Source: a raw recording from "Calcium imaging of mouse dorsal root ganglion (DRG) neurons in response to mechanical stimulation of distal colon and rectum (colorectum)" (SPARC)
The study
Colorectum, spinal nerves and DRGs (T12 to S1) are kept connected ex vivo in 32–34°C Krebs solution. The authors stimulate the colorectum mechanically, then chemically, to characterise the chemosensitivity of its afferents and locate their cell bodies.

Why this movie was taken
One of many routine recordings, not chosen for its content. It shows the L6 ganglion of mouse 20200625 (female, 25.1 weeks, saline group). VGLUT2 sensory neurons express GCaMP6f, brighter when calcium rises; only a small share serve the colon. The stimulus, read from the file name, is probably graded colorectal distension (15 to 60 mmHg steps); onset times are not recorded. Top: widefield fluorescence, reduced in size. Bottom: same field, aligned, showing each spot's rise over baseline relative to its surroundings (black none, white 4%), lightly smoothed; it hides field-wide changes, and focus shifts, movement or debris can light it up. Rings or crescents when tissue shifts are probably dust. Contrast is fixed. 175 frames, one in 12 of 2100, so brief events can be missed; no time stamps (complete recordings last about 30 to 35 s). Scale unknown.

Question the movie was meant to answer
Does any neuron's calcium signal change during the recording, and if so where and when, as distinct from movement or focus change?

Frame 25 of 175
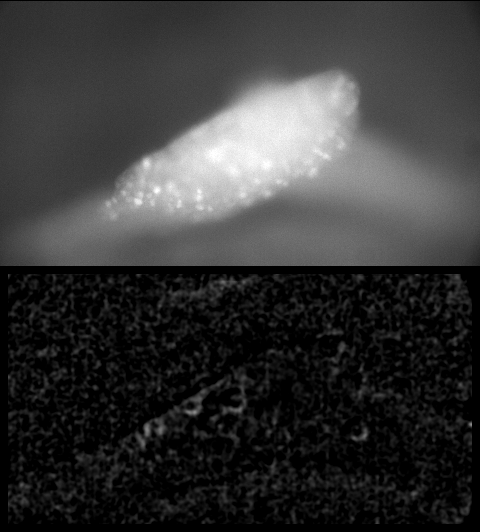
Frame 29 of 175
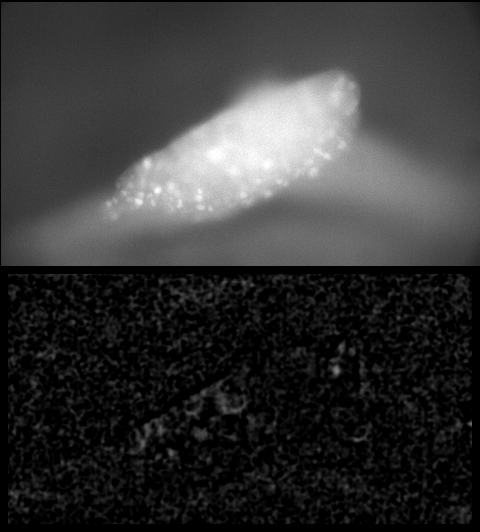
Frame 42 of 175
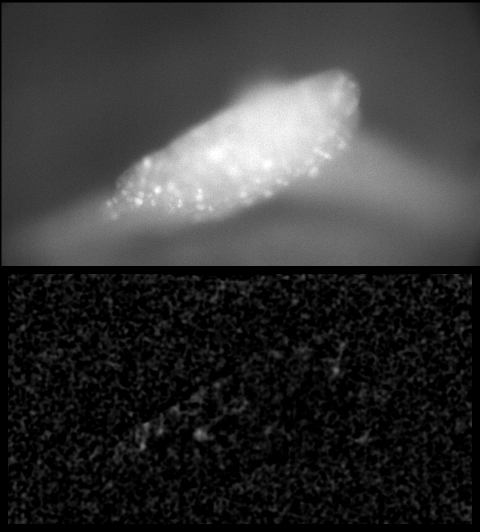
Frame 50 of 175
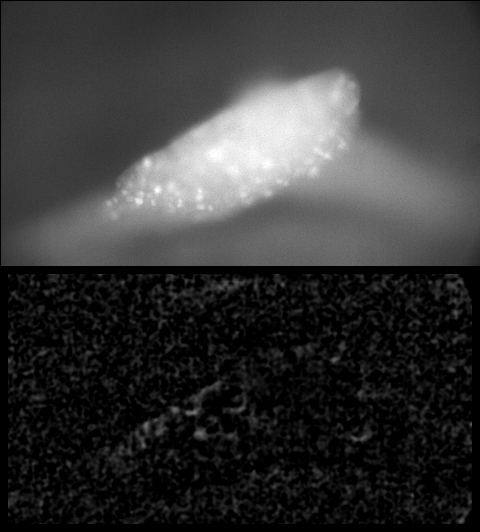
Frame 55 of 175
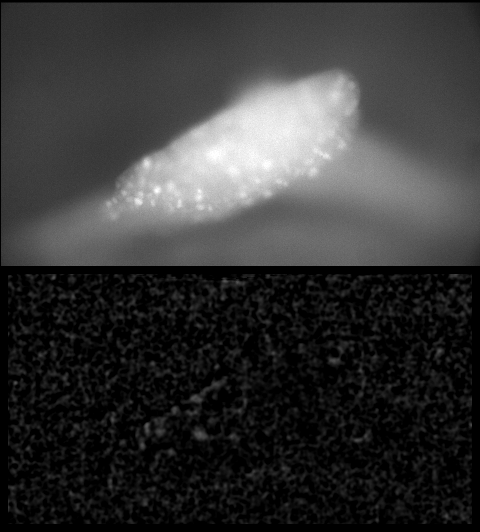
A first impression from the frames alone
Blunt-end neuron does not scale with the inferred steps and is weakest in the last. Set against the displacement cycle, the neuron's calcium rises near 28 and 37 in the first hold, climbs from 65 to a peak of about 4% near 74 in the second, peaks near 91 and 100 then goes silent by about 105 in the third, and gives only a small rise near 133 in the fourth. Onset lags the outward shift by about 3, 9, 3 and 13 frames. A simple slowly adapting stretch afferent should fire more at each higher step. If the steps are ascending distension, the cell could be adapting or fatiguing across steps, failing to conduct into the soma, or served by another organ and firing irregularly. Its transient near 13, before any shift, favours some spontaneous activity. The rises are seen; the relation to pressure is inference.

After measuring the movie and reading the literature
Sensory neuron's activity does not scale with stretch
In one recording a single nerve cell was bright during the first three of four apparent colon-stretch steps, nearly dark in the fourth and bright again after the stretch ended, so it did not simply tire, but one recording cannot say whether stretch drove it.

What could not be tested comes first. No pressure was logged, no stimulus-free recording was available, and neither the receptive field nor descending steps were examined. Whether stretch drives this cell is therefore open.

The neuron is real. Near the blunt end of the L6 ganglion one round, stationary spot brightens and fades over seconds. Its peaks in the four holds are about 3.3, 5.1, 4.9 and 1.7%, and hold 4 is lowest in all 24 fitting variants. The first reader is right about this recording: no growth with the steps, weakest in the last. The four holds fit the published 5-s steps and recur in three companion recordings; ascending pressure remains inferred.

Processing did not create the pattern. At equal displacement within hold 3 the cell averages 3.44 and then 0.69%; in holds 2 and 4, again nearly equal, 2.73 and 0.34%. Keeping one frame in twelve gives about five samples per second against published transients of 1.31 s, so whole transients should seldom be missed, though spikes cannot be counted. Widefield blur mixes neighbours, handled by a joint fit, and a percentile baseline would hide tonic firing.

The claim omits two facts. The cell stays high through the second gap and fires after the last return, reaching 3.9%; 0 of 131 control sites reach either peak. Simple fatigue or axonal failure would not predict that burst, though rebound on release could. Conversely, the frame-13 transient cited for spontaneous activity is within noise and centred elsewhere.

Evidence against my reading is substantial. Four of five secure events fall in holds, as do 47 of 69 active frames, against 55% expected from hold time. The first rise coincides with the first shift. Hold-minus-gap is positive in both recordings, p = 0.09 here and 0.006 in the second, and both peak late in hold 2. The post-release burst does not recur in the second recording.

That second recording, where the cell is faint, also does not repeat 'weakest in the last' (2.2, 4.2, 2.0, 2.6%). Its step-aligned trace does not significantly match (r = 0.18-0.24 in ten variants), while two step-following sites match at 0.95 and 0.82, although those may be partly motion-driven.

I favour irregular ongoing activity, loosely or not coupled to distension, at about 50%. The nearest study, from the same laboratory, classifies 791 colorectal afferents by threshold and, in the passages read, describes no such cell; irregular firing of rectal nerves is known in humans. What is left is one example trace, a caution against classifying a cell from one ascending series.

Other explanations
1. Stretch afferent that adapts or fatigues across steps: about 20%. For: holds 1-3 active, hold 4 not. Against: post-release burst of 3.9%; high gap 2; in Lyr2 hold 4 (2.6) is not below holds 1 and 3 (2.2, 2.0), though these are near noise.
2. Driven by gut or other smooth-muscle contractions: about 15%. Would give bursts loosely tied to steps; wall movement and pressure unrecorded, so untested.
3. Non-monotonic pressure response with rebound on release: about 6%. Fits this movie; Lyr2 shows neither hold-4 suppression nor a post-release burst.
4. Conduction failure into the soma: about 3%. Untestable without spikes; silence of about 105-130 includes a gap.
5. Motion, focus, dust or processing artefact for the main rises: about 3%. At equal displacement in hold 3 (5.78 and 5.76 px) the cell averages 3.44 then 0.69; holds 2 and 4 at 4.47 and 4.56 px give 2.73 and 0.34. The small rises at 13 and 51 may be artefact.
6. Bleed from neighbour (327,108): excluded for large rises by the joint fit.
About 3% is left for other causes.

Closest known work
Nearest: PMC6513768 (opened): same laboratory, assay and 5-s steps, 791 lumbosacral colorectal afferents from 14 mice; sorts cells by threshold and warns that calcium magnitude varies between neurons. No irregular or last-step-silent cell in the passages read. Left as new: only one example trace of a neuron that does not scale with steps; no new principle.
PMC7991386 (opened): as above.
PMC6288476 (opened): review; some mouse colorectal afferents have low thresholds, wide dynamic range and steep distension profiles, unlike this cell.
PMC5298880 (opened): irregular spontaneous firing in 24 of 28 human rectal nerves, with quiet periods to 30 s; multiunit, human, no imaging.
PMC11017743 (opened): spontaneous calcium transients in mouse L4 DRG, silenced by nerve lidocaine; inflammatory pain models, in vivo.
PMC3791392 (opened): stretch-induced ongoing calcium transients in colonic afferent endings, not somata.

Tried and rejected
Fixed-disc ROI/ring ratio: contaminated by the neighbour and edge, replaced by a joint fit. Bright Lyr2 spot (327,110) as the same cell: rejected, it is the neighbour. Hold-minus-gap as proof of independence: rejected, because the two positive-control sites give only p = 0.187 and 0.054. Those controls track displacement and may be partly motion-driven. The small rises at 13, 51 and 134 as evidence for spontaneous firing: rejected, within noise. Counting irregular cells by eye: replaced by a rule; of 16 picked sites (14 besides A and its Lyr2 neighbour), 12 did not have their largest response, within 10%, in hold 4, and 12 reached at least half their maximum outside holds. Sites were hand-picked, may repeat across layers, and one positive control also meets the second criterion, so this is not a population estimate.

